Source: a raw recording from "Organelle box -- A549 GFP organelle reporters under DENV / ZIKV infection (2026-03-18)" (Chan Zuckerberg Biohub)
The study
Live A549 human lung adenocarcinoma cells, each well carrying one GFP-tagged organelle marker (six in all), were imaged in 3D every 6 h on a spinning-disk confocal, either infected with dengue or Zika virus or left uninfected (two wells).

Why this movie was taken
It is one field of uninfected control well B4, from a collection made to compare organelle reporters with and without infection; it was not chosen for any event. Left: GFP-tagged ATG101, a marker for autophagosome formation sites, as a maximum projection that may not span the cells' whole depth. Right: one plane of label-free phase reconstructed from brightfield. Scale 0.353 µm per pixel. There are only 4 frames, at 0, 6, 12 and 18 h after the first; cells can move, divide or detach unseen between them. Fluorescence is reduced in size, with gamma 0.7 and fixed contrast; the brightest parts can saturate. No correction for bleaching, drift or focus was added. Predicted nucleus and membrane channels are not shown. Fields of one well may overlap and are not independent replicates.

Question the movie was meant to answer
Without virus, how are the ATG101 signal and the cells' shape, number and arrangement seen at each time point, and do they differ between time points?

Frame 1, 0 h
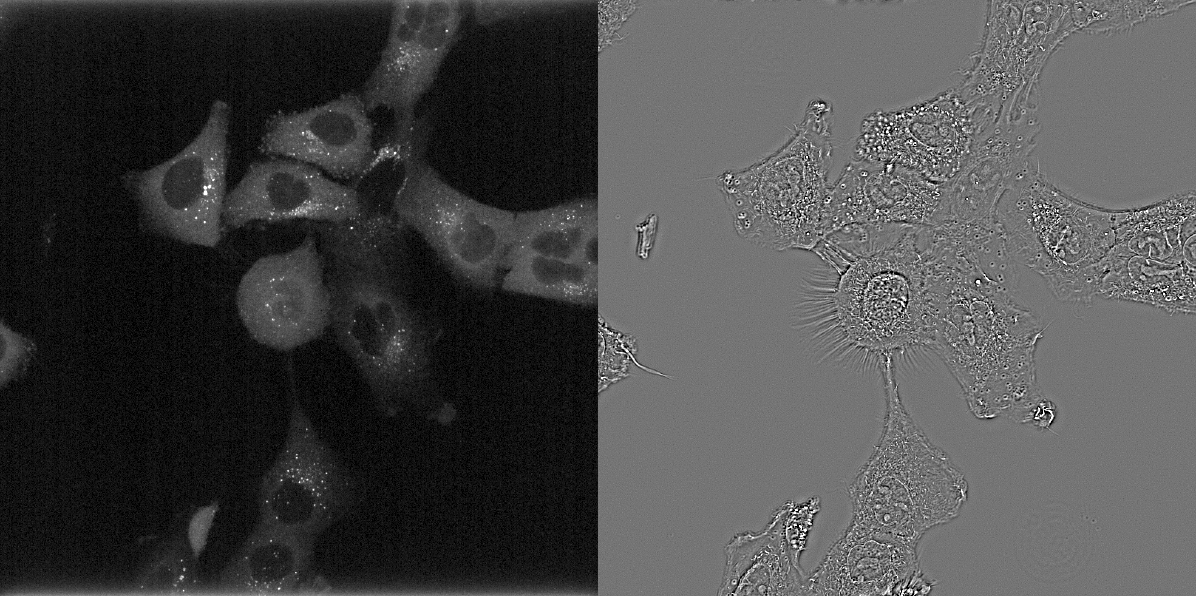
ATG101 belongs to the ULK1 complex, with ULK1, ATG13 and FIP200, which starts autophagy. Other work shows that ATG101 stabilises ATG13, and that the complex gathers from the cytosol into puncta at ER-associated sites where autophagosomes begin. Nutrient-rich cells keep mTORC1 active, which restrains ULK1, so only modest basal turnover is expected. This uninfected well asks how stable that baseline is over 18 h, for comparison with virus.

Most ATG101 is now diffuse in the cytoplasm and largely excluded from nuclei, with puncta added to that pool. Many puncta cluster on one side of the nucleus, as expected for a crowded perinuclear region of organelles. Some may be initiation sites, but without a second marker or flux measurement, lysosomal autofluorescence or tag aggregates remain possible. Reporter level differs between neighbours; one dim cell among the upper group probably shows little more than puncta around its dark nucleus.

The cells form loose, spread groups with open substrate between them. One central cell has rounded while retraction fibres still tether it, and its nuclear exclusion is weak, probably because it is entering or leaving mitosis, though detachment is possible. Its neighbour and a cell in the right-hand group appear to contain two nuclei or a lobed one.

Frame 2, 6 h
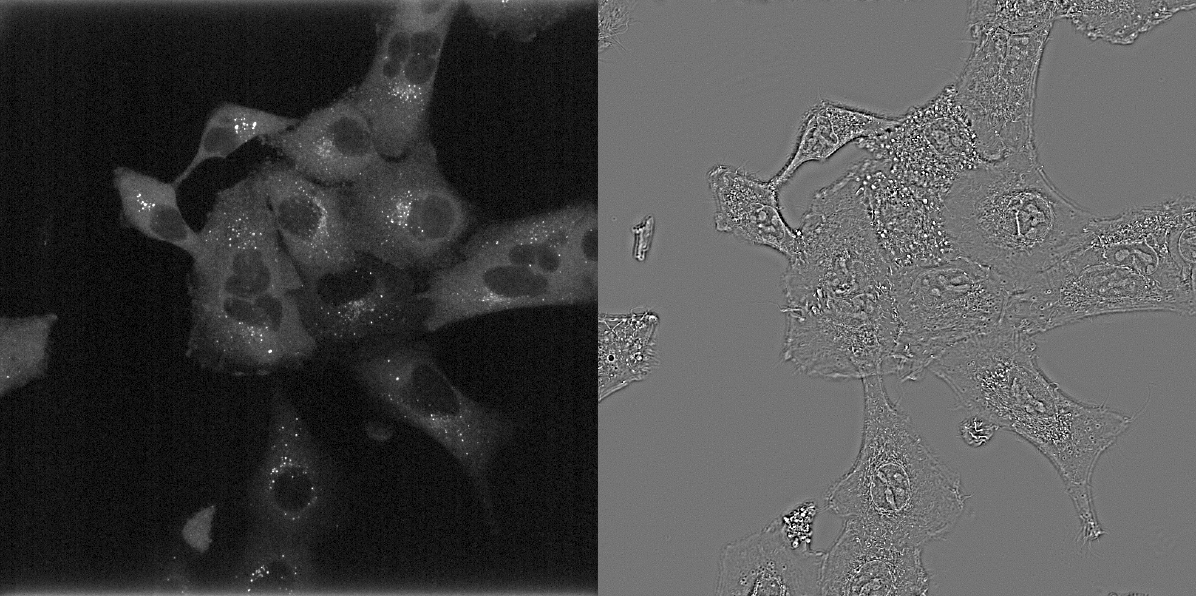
Two cells have probably divided and the group drew together, while the ATG101 baseline changed little. The rounded central cell has probably completed mitosis and respread: its place is now held by a broad, flat sheet with two lobed nuclear groups and a cluster of puncta on the far side of each. That mirrored layout fits sister cells, though without a clear border between them, failed cytokinesis is possible. Either way, detachment now looks unlikely. The cell at the left edge of the group has probably also divided, as two smaller cells joined by a thin process now lie there, and both carry large, bright puncta like those it had at 0 h.

In other work ATG13, ATG101's partner, stays at a forming autophagosome for only about 3 min (PMC7138195), so these large puncta, if inherited, are more likely lysosomes or tag aggregates; repeated formation could also explain them.

Respreading and migration have closed much of the central open substrate. ATG101 remains mostly diffuse, nucleus-excluded and juxtanuclear in its puncta, and puncta per area of cells are about the same as at 0 h, giving no sign of group-wide autophagy induction.

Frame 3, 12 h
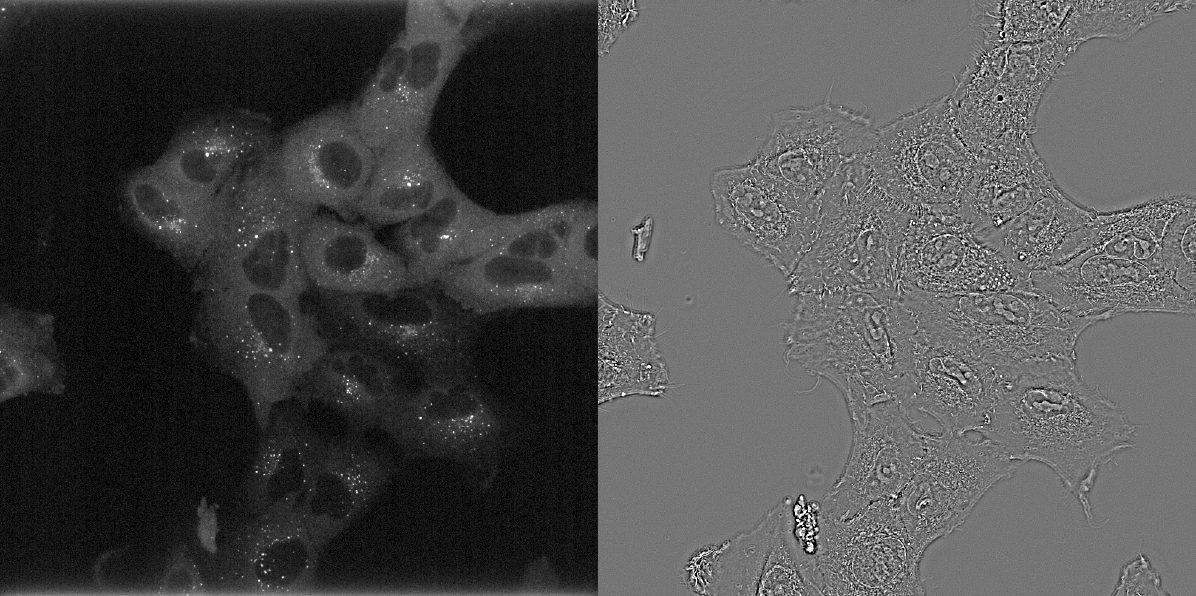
Cells probably kept dividing and joined into a more continuous sheet, with no group-wide rise in ATG101 puncta. Three cells have probably divided unseen: the large round-nucleus cell on the right of the upper group, and two dimmer cells below, are each replaced by adjacent smaller cells with similar reporter levels. Several of these nuclei are lobed, as the central pair's were at 6 h, which fits nuclei still reforming after mitosis. Each probable daughter has its own juxtanuclear puncta, so the perinuclear arrangement seems to be re-established, though migration could confuse the pairings.

The central pair's lobed nuclei have become smoother ovals, and a faint phase boundary may now lie between them, making failed cytokinesis less likely. The small left pair has flattened, closing the gap beside it. Its largest bright clumps have shrunk by roughly half, yet the pair carries about as many puncta as at 6 h. That fits clumps loosening or dispersing as the cells spread better than wholesale clearance, and it weakens the case for compact, inherited aggregates. Elsewhere ATG101 remains mostly diffuse and nucleus-excluded, consistent with a steady baseline, although flux is unmeasured.

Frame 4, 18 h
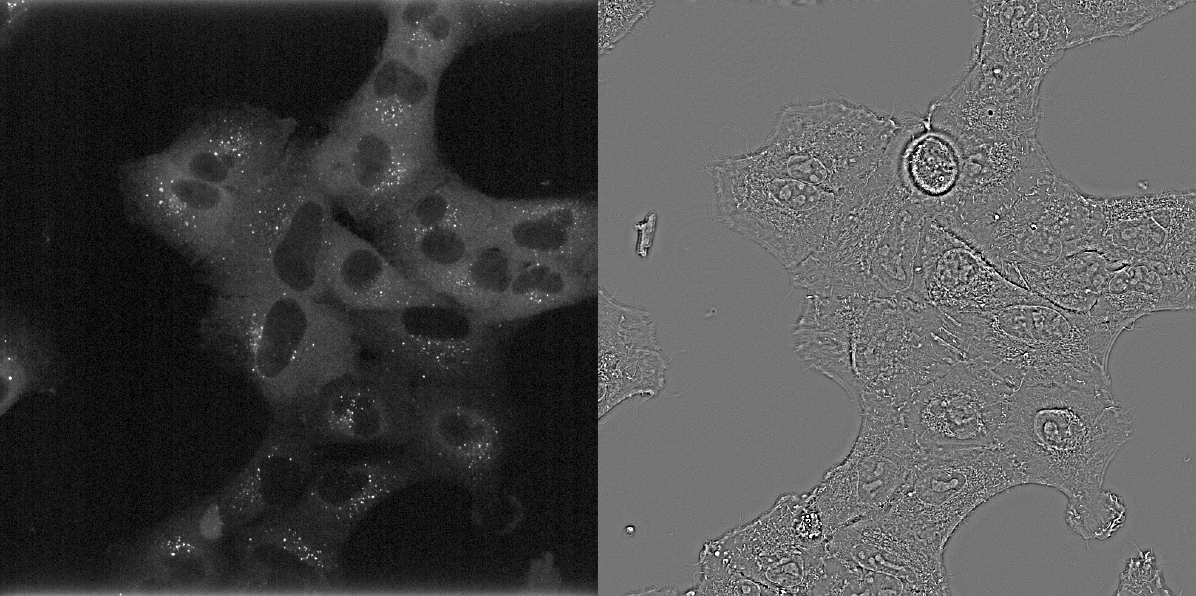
The sheet keeps reorganising while the ATG101 baseline holds. One upper cell has rounded up about where the round-nucleus cell with puncta on its left lay at 12 h, still tethered by a thin strand. It has probably entered mitosis. ATG101 at its place is diffuse, about as bright as in the cell rounded at 0 h, with almost no puncta and no dark nucleus, only a dim core about 4 µm across that may be condensed chromosomes. In other work autophagy initiation, followed by ATG13 and WIPI2 puncta, is repressed in mitosis (PMC7138195). A dying cell lying on the sheet remains possible, since the layer below may add to the signal. The nucleus beside it may belong to a neighbour that moved in.

The central pair's nuclei are now roughly half as large again in area and still smooth, as expected of daughters growing through interphase. Most of the other probable daughters' lobed nuclei have also become more compact or oval, which supports lobing there as a passing, post-mitotic shape. The multilobed nucleus in the right-hand group is different: it was already lobed at 0 h, so its lobing is lasting and needs another cause.

The left pair's nuclei have moved close together inside a broad, spread margin, with puncta now on their outer sides. This leaves their separation into two cells uncertain. Puncta are more widely spaced in the central and left pairs, probably as these cells spread, but there is no group-wide rise in puncta, and flux remains unmeasured.

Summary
ATG101 is part of the ULK1 complex, which in other work gathers from the cytosol at ER-associated sites to start autophagosomes. While nutrients keep mTORC1 active, that activity is restrained.

Throughout this movie, most ATG101 stayed diffuse in the cytoplasm and largely excluded from nuclei, with puncta mainly beside them. Around that steady pattern, the cells multiplied and reorganised. At 0 h they formed loose groups, and one central cell was rounded on retraction fibres. By 6 h a spread pair had probably replaced it, and two smaller cells stood in place of the left cell. By 12 h several more cells had probably divided unseen, and the groups had joined into a more continuous sheet. By 18 h the sheet had spread slightly further, and one upper cell had rounded, probably for mitosis, with diffuse ATG101, almost no puncta and no dark nucleus. Many probable daughters carried their own juxtanuclear puncta, so the arrangement was apparently kept or rebuilt after division. Most of their nuclei were lobed when first seen and smoother in the next frame.

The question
Partly answered. At all four times, ATG101 is mainly cytoplasmic with juxtanuclear puncta, and no frame shows a group-wide change: puncta per area of cells stay near 10 per 1000 µm², and the diffuse level falls by less than a tenth. Individual cells do differ: the left pair's puncta include large clumps at 0 and 6 h but only smaller ones at 12 and 18 h, and puncta in the central and left pairs are more widely spaced at 18 h. Cell number and arrangement clearly change, from roughly a dozen cells in open groups at 0 h to nearly twenty in a joined sheet by 18 h, not counting cells cut by the field edge, by division and perhaps immigration. Cells cover a little over 40% of the field at first and nearly 60% at the end. Shapes become flatter and more closely fitted. Six-hour gaps, a possibly partial projection, uncorrected bleaching and focus, and no flux measurement rule out claims about autophagy rate. One field cannot represent the well.

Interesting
1. Some cells at the top and right are multilobed or multinucleate in all four frames, unlike most of the probable daughters, whose lobes smooth out. Other uninfected fields contain similar cells, so this is probably a trait of the culture. It could reflect failed cytokinesis or chromosome missegregation, possibly with polyploidy. I am fairly sure of the shape, unsure of the cause. Minute-scale imaging with DNA and membrane labels would show how it arises.

2. Puncta lie on the far sides of the central pair's nuclei at 6 h and the left pair's at 18 h. Sister cells may place centrosomes and organelles as mirror images after division. Confidence is low to moderate, because divisions were unseen. Tracking divisions with centrosome and Golgi markers would test it.

3. The left pair's large clumps at 0 and 6 h are smaller by 12 h, while the pair's number of puncta hardly changes from 6 to 18 h. This fits clumps dispersing, whether lysosomes, aggregates or autophagy sites, or simply flatter cells, better than wholesale clearance. The change is fairly clear, its identity unknown. Full-depth imaging with FIP200, WIPI2 and LAMP1, untagged controls, and LC3 flux with bafilomycin would help separate these.

